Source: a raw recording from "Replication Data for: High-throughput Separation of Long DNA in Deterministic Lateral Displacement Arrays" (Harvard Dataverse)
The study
The authors drive purified, dye-stained DNA by pressure through micropillar arrays and record its lateral position at inlet and outlet for different DNA lengths, concentrations, flow speeds and devices. There are no cells; transport is passive.

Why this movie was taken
It is one of a set comparing two devices with similar nominal critical diameters but different row shifts (device 1: 1/50, device 2: 1/20) at several pressures. The sample is phage T4 DNA (166 kbp), 2.3 µg/mL, a dilute concentration chosen to limit concentration effects, in 0.9x TE plus Pluronic at 22 °C. This is device 1 (pitch about 18 µm, gaps 2.8 µm), outlet region, 100 mbar; mean gap speed about 650 µm/s (inferred). Sample enters along one side, next to DNA-free buffer; flow is bottom to top (inferred). Grey is widefield fluorescence of YOYO-stained DNA; pillars are unstained. 10x, 1.6 µm/pixel, single panel. 220 consecutive raw frames, 51.7 ms apart (50 ms exposure), 54.28-65.61 s of a 120 s recording; flow start unknown. Moving DNA is motion-blurred and apparent pattern motion may be aliased. Fixed contrast, light smoothing.

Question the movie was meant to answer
How is T4 DNA distributed across the array width at the outlet of this device at this pressure, and is that distribution steady?

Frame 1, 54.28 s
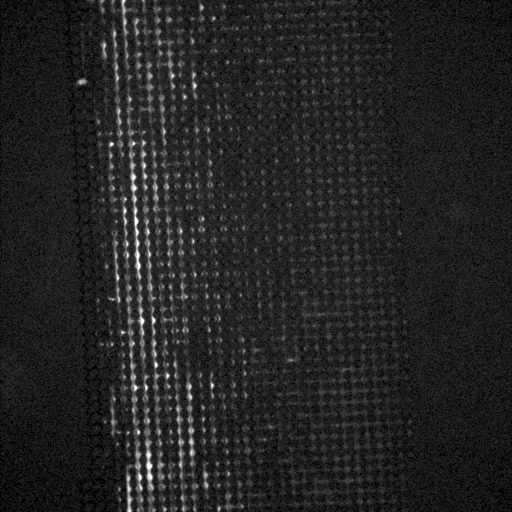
The system is a passive one: purified T4 DNA, about 166 kbp per molecule, carried by pressure-driven flow through a forest of pillars. At rest, each YOYO-stained molecule is a flexible coil micrometres across, comparable to the 2.8 µm gaps. In DLD generally, each row is shifted slightly sideways. Particles below the critical diameter follow the mean flow, while larger ones are bumped along the pillar tilt. For rigid spheres, the usual formula [PMC6630740] puts that diameter near 0.6 µm here. DNA blurs the rule because shear can stretch and compact it. The experiment asks where T4 DNA exits at 100 mbar, and whether that distribution holds steady.

At this moment the DNA is unevenly spread. Most of it travels in several lanes near one edge of the array, leaving a thin DNA-poor strip at the wall, while a weak, patchy signal extends across the remaining width. Going downstream, the pillar columns lean toward the DNA-rich edge by about one lane in 50 rows, so this is the side to which bumping would carry DNA. At about 650 µm/s, a molecule crosses roughly two rows per exposure, so lanes lit over many more rows probably hold several molecules in file. In the dimmer region, faint rims and cross-links suggest that some DNA lies around pillars and between neighbouring ones. Without the inlet profile, one frame cannot show how far the DNA was displaced, nor whether the pattern is stable.

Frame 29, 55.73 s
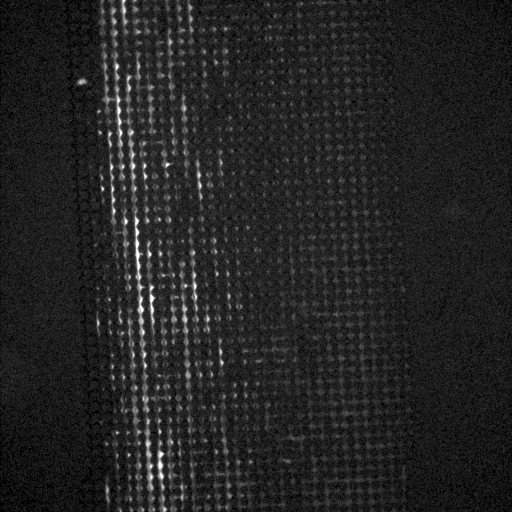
The T4 DNA flows through the array in files that keep their lanes, so the overall distribution holds while individual lanes fill and empty. Files can be followed step by step, all moving in the inferred flow direction. In most of the band they travel at roughly 500-600 µm/s, crossing the field in about 1.5 s, so nearly all the DNA now in these lanes is newly arrived. Yet the brightest lane is the same one and the band still hugs the same side, behind the DNA-poor strip. The profile is therefore steady over about one transit.

The load shows no sign of spilling into the next lane inward between the upstream and downstream ends, some 46 rows. With a 1/50 shift, zigzagging DNA should drift most of a lane that way over this distance. The lanes instead run with the tilted columns, which favours bumping.

Speed differs across the band. DNA at its inner edge travels at only 200-300 µm/s, probably because it samples slower streamlines or is repeatedly held up at pillars. The abrupt ends of the lit stretches move with the files, which suits a discrete, uneven supply and argues against fixed deposits.

The dim lattice farther across barely changed; it could be sparse DNA arriving continuously, or partly DNA held on or between pillars.

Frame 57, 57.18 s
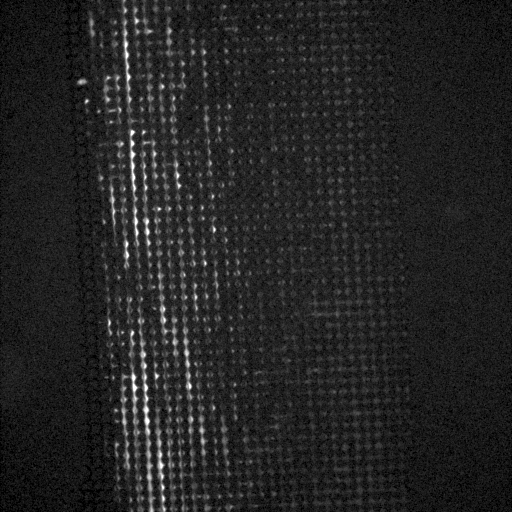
Next to the DNA-poor strip, the T4 DNA is hindered and changes lane. A short file in the outermost lane comes straight downstream for about 40 rows at roughly 490 µm/s, then slows just before the bright border spot, and a link appears across to the next lane. In the neighbouring lane, two files in turn (about 56.3 and 56.9 s) bend around a pillar into the lane farther in. The border spot has not moved, so it is probably adsorbed DNA or an aggregate. It probably obstructs these edge lanes and diverts some DNA inward, the only clear lane changes so far.

Elsewhere, the supply through the band is intermittent. The brightest lane, occupied almost without a break until just before this frame, now has a dim gap midway along the field, with strong files behind it. A bright file in a neighbouring lane appears to have advanced roughly 160-170 µm in the last quarter-second. Uneven numbers of molecules following one another would explain the gap without any change in sorting.

Across the array, the weak lattice persists, but individual cross-links between pillars come and go. This weakens the idea of mostly trapped DNA and favours sparse, continuing transport, though some retention remains possible. The overall distribution is still quasi-steady.

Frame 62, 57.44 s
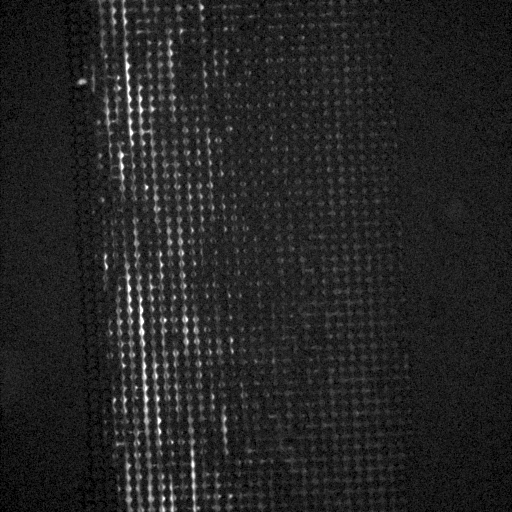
The T4 DNA advances as intact files along individual lanes. The trailing end of one bright file moves about 120 µm downstream in 0.26 s in fairly even steps, and a short file beside the DNA-poor strip moves about 100 µm, roughly 400-480 µm/s. This is below the inferred gap speed, as expected if flow widens and slows between gaps and DNA near pillars samples slower streamlines.

The gap behind the file travels with it, supporting uneven supply. Keeping a lane over so few rows does not by itself prove bumping, since with a 1/50 shift even zigzagging DNA would change lanes only about once per 50 rows.

At the border, one spot stays fixed, probably adsorbed DNA or an aggregate. The compact spot just upstream of it behaves differently. It holds still for about 0.15 s, then draws out into a short streak and moves on downstream past the fixed spot, apparently in the next lane inward. It is therefore probably a molecule or short file held up at the obstruction and then released by the flow, taking a detour around it. The broad distribution holds.

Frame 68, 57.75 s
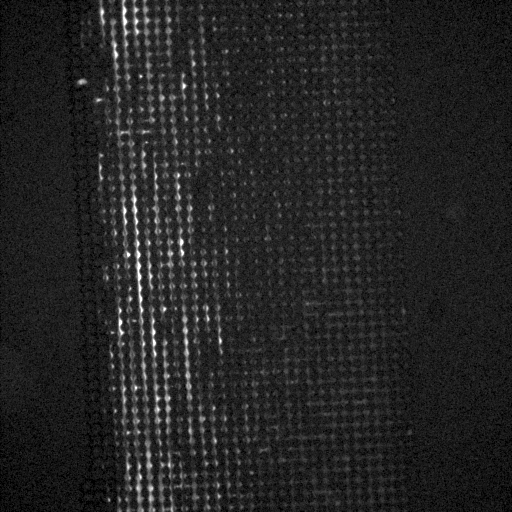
The T4 DNA keeps arriving in files, while some molecules are held back among the pillars. A short file beside the DNA-poor strip moves about 150 µm downstream in 0.31 s, in steps of roughly 25 µm. That is about 490 µm/s, and it stays along its pillar column for about eight rows. The front of the next dense group, in the brightest lanes, advances at roughly 400 µm/s. The gap ahead of it moves with it, so supply still explains the gap better than lane loss.

In the same band, a cross-link spanning several lanes stays at one pillar row while DNA passes. A compact spot just upstream of it appears and lasts about 0.2 s, fading. These are probably molecules snagged or draped around pillars where flow is slow, so the earlier reading of cross-links as transient needs qualifying: some persist. Another spot appears near the fixed one at the border, but too late to call it stuck. The overall distribution remains quasi-steady.

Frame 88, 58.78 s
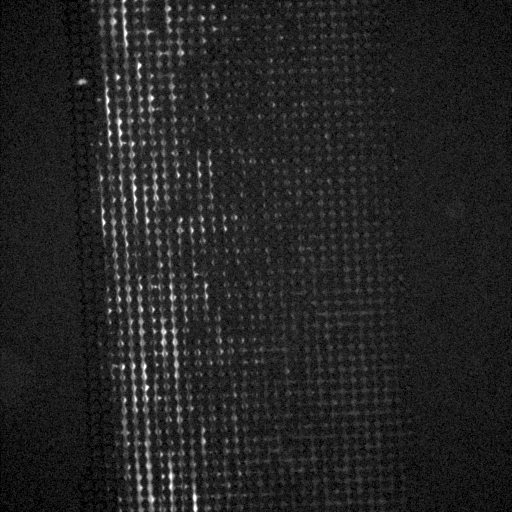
The T4 DNA still exits in the same broad band, but its load has shifted among lanes, with more now travelling in those bordering the DNA-poor strip. One long file there can be followed: its trailing end advances about 180 µm in the last 0.36 s, roughly 500 µm/s, along the same pillar column for some ten rows. The outer lanes are therefore probably filling with DNA delivered from upstream rather than by molecules hopping across within view.

Toward the band's inner edge, several neighbouring lanes light up at the same pillar rows. Supply fluctuations may span lanes, molecules may briefly pause together, or independent files may simply have lined up by chance; this frame alone cannot separate these.

The cross-link spanning several lanes has gone from its row, while shorter ones have come and gone nearby, so retention inside the band appears mostly brief. The bright border spot remains fixed, consistent with adsorption, but the link beside it has faded to a trace. The sparse lattice farther across persists, so the distribution remains quasi-steady.

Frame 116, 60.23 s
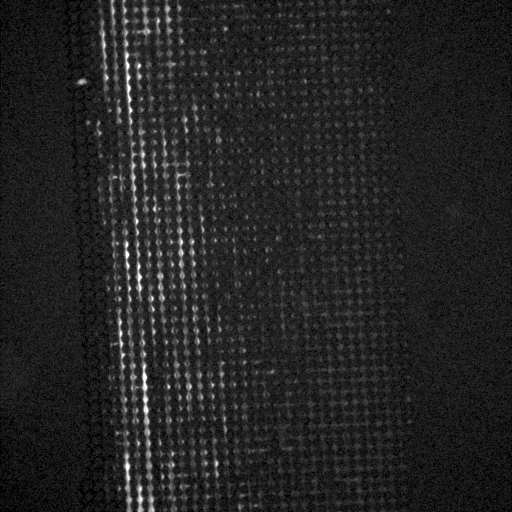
The T4 DNA keeps favouring one lane a little inside the border of the DNA-poor strip, while the load in the lanes on either side rises and falls. That lane now carries signal along nearly the whole field, with one dimmer stretch, and it has stayed heavily filled for about 0.7 s. Such long occupancy means molecules are being fed into it repeatedly, probably reflecting how DNA was sorted or entered upstream. The outermost lanes, well filled at the last note, have thinned midway along the field, so that shift was temporary.

A bright file in an outer lane appears to advance about 115 µm in the last 0.26 s, roughly 440 µm/s, in line with earlier estimates, though the match is tentative at this spacing. New cross-links now join neighbouring lanes inside the band, consistent with brief snagging or draping around pillars.

The fixed border spot and sparse lattice persist. The distribution is steady in its overall position, but lane occupancy still fluctuates in under a second.

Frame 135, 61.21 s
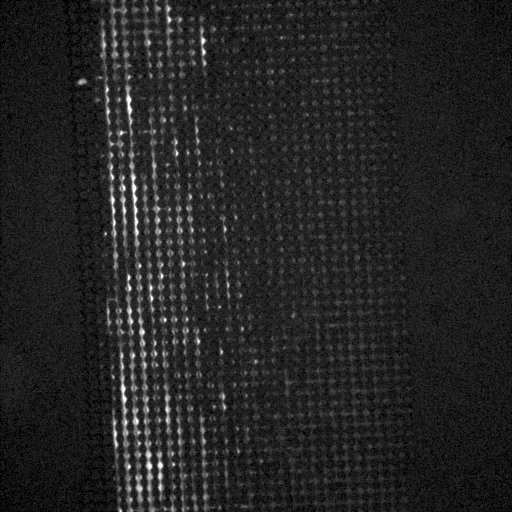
The T4 DNA keeps its files in lane over most of the field. A short, isolated file at the inner edge of the band, where sparse traffic makes matching safer, is followed from frame to frame for about 1 s. It moves roughly 600 µm downstream, at about 600 µm/s, and stays in one pillar column for some 34 rows. A second file, in an outer lane near the DNA-poor strip, covers about 170 µm in 0.3 s. Much other DNA at the inner edge is slower, so molecules in neighbouring lanes, or even in one lane, probably differ in which streamlines they sample and how often they snag.

Thirty-four rows fall short of the roughly 50-row zigzag interval, so this file alone does not settle the mode. The band as a whole is more telling. Its lane-by-lane load is the same at the upstream and downstream ends, without the inward drift of most of a lane expected from zigzagging, which favours bumping. The outer file's front now bends toward the next lane, perhaps DNA draped around a pillar.

The outer lanes have refilled while the favoured lane shows gaps, again pointing to uneven supply. The band, fixed border spot and sparse lattice persist.

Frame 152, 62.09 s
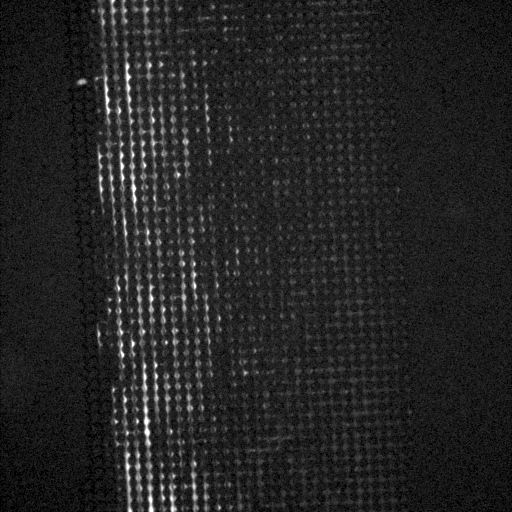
The T4 DNA now reaches slightly farther toward the wall, with short files travelling in lanes at or just inside the DNA-poor strip. One file in the outermost lane moves about 140 µm downstream in the last 0.3 s, roughly 450-500 µm/s. It is therefore carried by the flow, unlike the still-fixed border spot. It has come from near the upstream end of the field along the same column, so its molecules were probably already sorted this far out; no lane hop is visible here. The band's outer edge thus fluctuates by about one lane.

At the inner edge, two sparse files move at roughly 500-600 µm/s, again along single pillar columns. Inside the band, a cross-link stays at one pillar row for about 0.3 s while files pass, then largely disappears, consistent with molecules snagging briefly and being released.

Gaps and dense groups still replace one another within lanes, while the sparse lattice persists. The overall profile remains quasi-steady, and lane-keeping continues to favour bumping.

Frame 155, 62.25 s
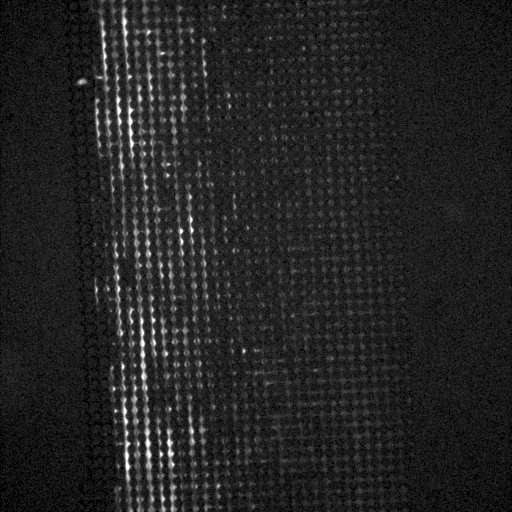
The T4 DNA arrives in dense groups that sometimes line up across lanes. In the outer part of the band, one group fills about four adjacent lanes, and the trailing ends of its outermost and innermost files start near the same pillar rows. Both advance about 75 µm in 0.16 s, roughly 480 µm/s. Files that keep pace look carried rather than paused together, so supply probably set this pattern. Whether that supply was shared is less clear: the loads of neighbouring lanes mostly rise and fall independently, and lanes that fluctuate separately will sometimes align by chance.

The short file inside the DNA-poor strip moves at nearly the same speed as the dense group, so crowding does not visibly slow or speed the DNA over this interval.

Meanwhile, a cross-link within the band and a small spot beside the fixed border spot keep their positions as files pass, consistent with DNA held briefly against or between pillars. No lane change can be identified, and the overall distribution remains quasi-steady.

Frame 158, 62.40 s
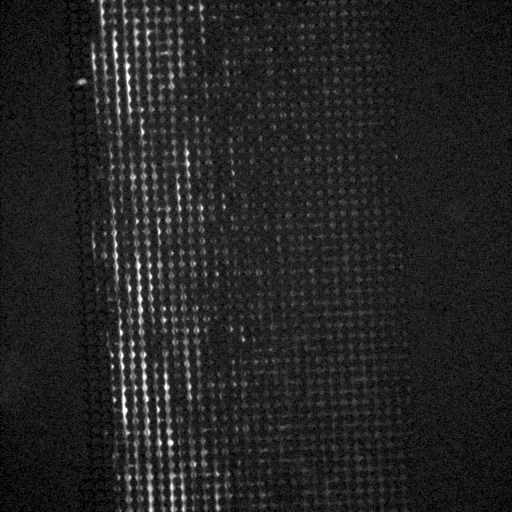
The T4 DNA travels at two paces: smoothly in the main lanes, and slowly, row by row, near the sparse region. The dense group in the outer band continues downstream, with the trailing end of its outermost file advancing roughly 75 µm in 0.16 s. The short file in the DNA-poor strip keeps pace, as do two staggered files in adjacent inner lanes, which largely preserve their offset. This supports carriage of an uneven supply, with no visible exchange between lanes.

In a lane just inside the band's inner edge, a compact spot behaves differently. It stays at one pillar row for about two frames, appears at the next row (about 18 µm), holds there again, and so on, always in one column. Its average speed is only about 200 µm/s, less than half that of the main band, and other DNA in this lane is nearly as slow. So regular a pattern suggests a molecule slowed at every row, probably by a slow streamline or brief contact with successive pillars, rather than one chance snag.

A cross-link within the band also holds position as files pass, and the border spot remains fixed. The overall distribution is unchanged.

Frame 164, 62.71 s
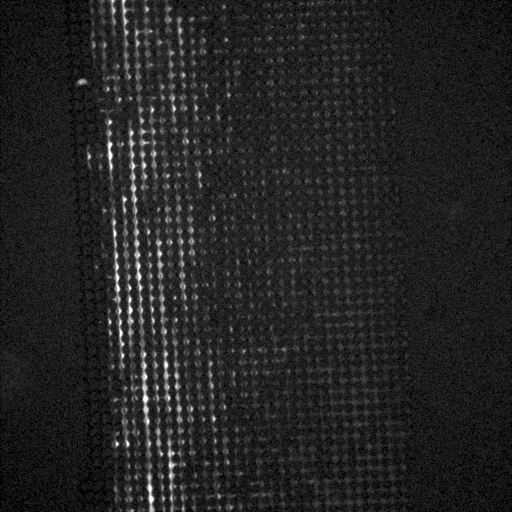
The T4 DNA carries on along its lanes, but not all of it at one speed. The short file in the DNA-poor strip moves about 145 µm downstream in 0.31 s (roughly 470 µm/s). A looser file at the band's inner edge covers about 170 µm in its own column, near 550 µm/s. The trailing end of the dense outer file, now fuzzier, advances only about 110 µm. Its last molecules may be lagging, perhaps through brief snagging or slower streamlines, as near the edge slow stragglers can be seen dropping behind faster files.

As the dense group moves on, a thinly filled stretch opens behind it in the outermost lanes, where a cross-link holds its row for at least 0.1 s. It may be DNA left on pillars by the group, or DNA simply easier to see once brighter files have passed.

The slow spot just inside the band keeps stepping downstream at about 250 µm/s for several more rows, growing fainter. DNA there is slowed rather than permanently retained. The overall distribution is unchanged.

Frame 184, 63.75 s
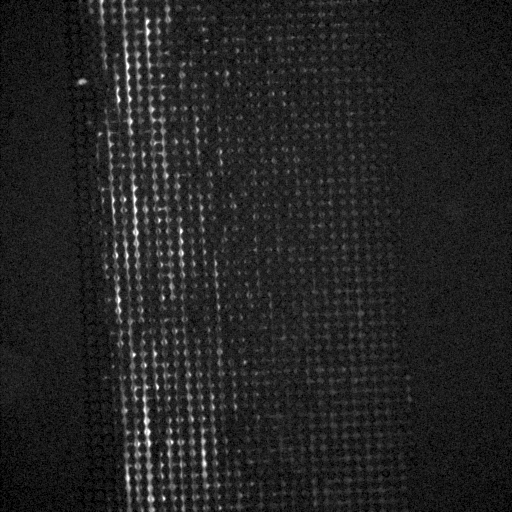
At the edge of the band, the T4 DNA is caught by the fixed border spot and then pulled free. The short file in the DNA-poor strip, which had run straight down one column at about 465 µm/s, stops just upstream of the spot near 62.97 s. It curls into a thin arc around the spot, lingers for nearly half a second in all, then leaves as a stretched streak in the same column, again at flow speed. This looks like a molecule, or a few, hooking on the obstruction and being unhooked by the flow. The spot is probably adsorbed DNA or an aggregate.

In the band, the trailing end of the outermost dense file travels roughly 380 µm in 0.7 s, about 550 µm/s, staying in its column for some 20 rows. Lag is therefore not a fixed property of crowded lanes. Behind it, the outermost lane has emptied at the upstream end, while lanes nearer the band's inner edge carry more DNA. The outer boundary has thus moved in by about one lane there, probably because of what arrived.

A cross-link inside the band stays at one pillar row for about 0.5 s as files pass. It is probably a molecule draped around pillars, though repeated capture at one site is possible. The sparse lattice persists, so the broad profile remains quasi-steady.

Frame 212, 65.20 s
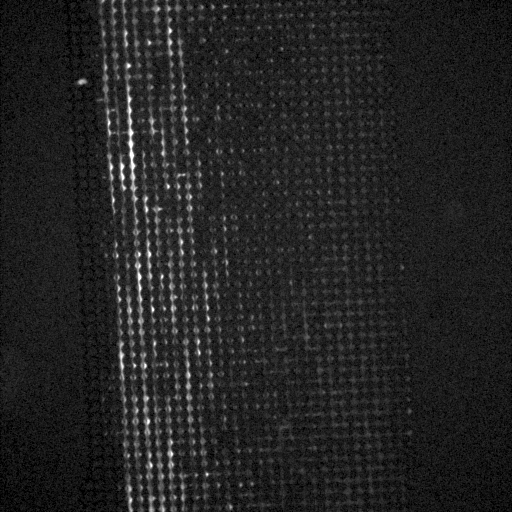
The T4 DNA shows an unusually well-aligned front across most of the band. Around 64.47 s, about eight or nine neighbouring lanes brighten from nearly the same pillar row, behind a thinly filled stretch. If this front matches the staggered one 0.26 s earlier, it moved roughly 130 µm, about 500 µm/s, so the DNA is carried rather than held. A shared pulse from upstream would look like this. However, lane loads have so far risen and fallen almost independently, so files lining up by chance is a serious alternative. The outermost lane has since refilled, so the inward shift was temporary.

Inside the band, a cross-link recurs at the same pillar site through most of this 1.45 s interval, fading and returning as files pass. The same site has lit up repeatedly before. It is probably a favoured spot in the array, perhaps an irregular pillar, that catches one molecule after another, rather than a single draped molecule.

The border spot, nearly empty strip and sparse lattice persist. Lane loads still fluctuate, but the outlet profile remains quasi-steady.

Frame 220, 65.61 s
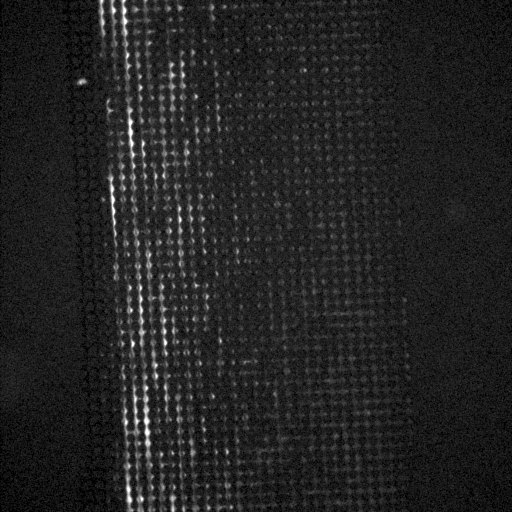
The T4 DNA enters a thinner, uneven stretch behind the earlier dense groups, so the profile holds while its load changes. In the two outer lanes that can be followed, an older file leaves downstream and separate files follow. Their fronts advance about 110 and 130 µm in 0.21 s, roughly 530 and 620 µm/s, in single columns. Neighbouring files therefore need not travel at one speed.

Within the band, a cross-link shifts one row downstream, then holds there for about 0.2 s, consistent with a molecule slipping from one pillar and catching on the next. Another stays for about 0.36 s at the favoured site that has caught DNA repeatedly, then disappears, consistent with release. In the outermost lane's gap, just upstream of the border spot, DNA curves around about one pillar, probably a hooked molecule.

The band, nearly empty strip, border spot and sparse lattice all remain. Over these 11 s the outlet distribution is steady in position but fluctuates lane by lane. The average load of each lane is also unchanged over the field's 46 rows, along columns that lean toward the DNA-rich wall. Zigzagging would have moved most of it inward by one lane, so bumping is strongly favoured for the band. Without the inlet profile, the total displacement remains unknown.

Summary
Pressure-driven flow carries purified T4 DNA through the pillar array. Each coil is comparable in size to the gaps and well above the roughly 0.6 µm critical diameter expected for rigid spheres [formula in PMC6630740], so it should be bumped unless shear makes it effectively smaller. From 54.28 to 65.61 s, most DNA travelled in a band near one side of the array, behind a nearly empty strip at the wall, with weak signal across the rest. Files of probably several molecules moved along single pillar columns, mostly at 400-650 µm/s, but only 200-300 µm/s at the inner edge, where some stepped row by row (62.40 s). One file kept its column for 34 rows (60.23-61.21 s). Supply within lanes was uneven: gaps travelled with their files (57.44 s). Lanes fluctuated almost independently, apart from occasional aligned fronts (about 64.47 s). One border spot never moved and is probably adsorbed DNA or an aggregate. DNA reaching it stalled, turned into the next lanes inward (56.3-57.4 s), or hooked and was pulled free (62.97-63.5 s).

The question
Largely answered for this excerpt. The distribution is strongly one-sided: about 70% of the signal above background lies in some eleven lanes, roughly the third of the array nearest one wall, with a thin DNA-poor strip outside and weak signal elsewhere. Frames at 54.28, 57.75, 61.21, 62.71 and 65.61 s show the same profile and the same brightest lane, so it is steady over 11 s, several transits. Individual lane loads change in under a second (57.18, 60.23, 65.20 s), but the band's total varies by only a few per cent.

The mode can also be read. Downstream, the pillar columns lean 1 in 50 toward the DNA-rich wall, and lane loads do not shift between the upstream and downstream ends, about 46 rows apart. Zigzagging would move most DNA inward by one lane, so the band is probably bumped. Near-wall flow could bend this, and without the inlet profile the total displacement is unknown. At 200 and 500 mbar in this device, the brightest lane is the same, the lanes outside it hold less and the inner lanes more. That lane may therefore mark a feature of the device rather than of T4. Longer steadiness is not shown, and intensity gives only relative DNA amounts.

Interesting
A single deposit reshapes traffic at the edge. The border spot is also present at 200 and 500 mbar, and the two outermost lanes lose signal downstream of it. I am fairly sure it hooks and diverts DNA, but not what it is made of. A fresh or cleaned device would show whether the outer lanes then fill.

Cross-links recur at particular pillars (63.75-65.61 s), and the same sites stand out at the other pressures. Irregular pillars that repeatedly catch DNA are likely. Hooking could stretch molecules, change their effective size and spread arrival times. Imaging the pillars at those sites, with short strobed exposures of sparse DNA at higher magnification, would test it.

Weak signal persists outside the band, often as rims or links at pillars. Small fluctuations in it move downstream even near the far side, so part of it is transported material rather than scattered light. It could be shorter, broken DNA following a different path, or full-length DNA that is not bumped; I am unsure which. A DNA-free control and sizing DNA collected from that region by pulsed-field gel would distinguish these.

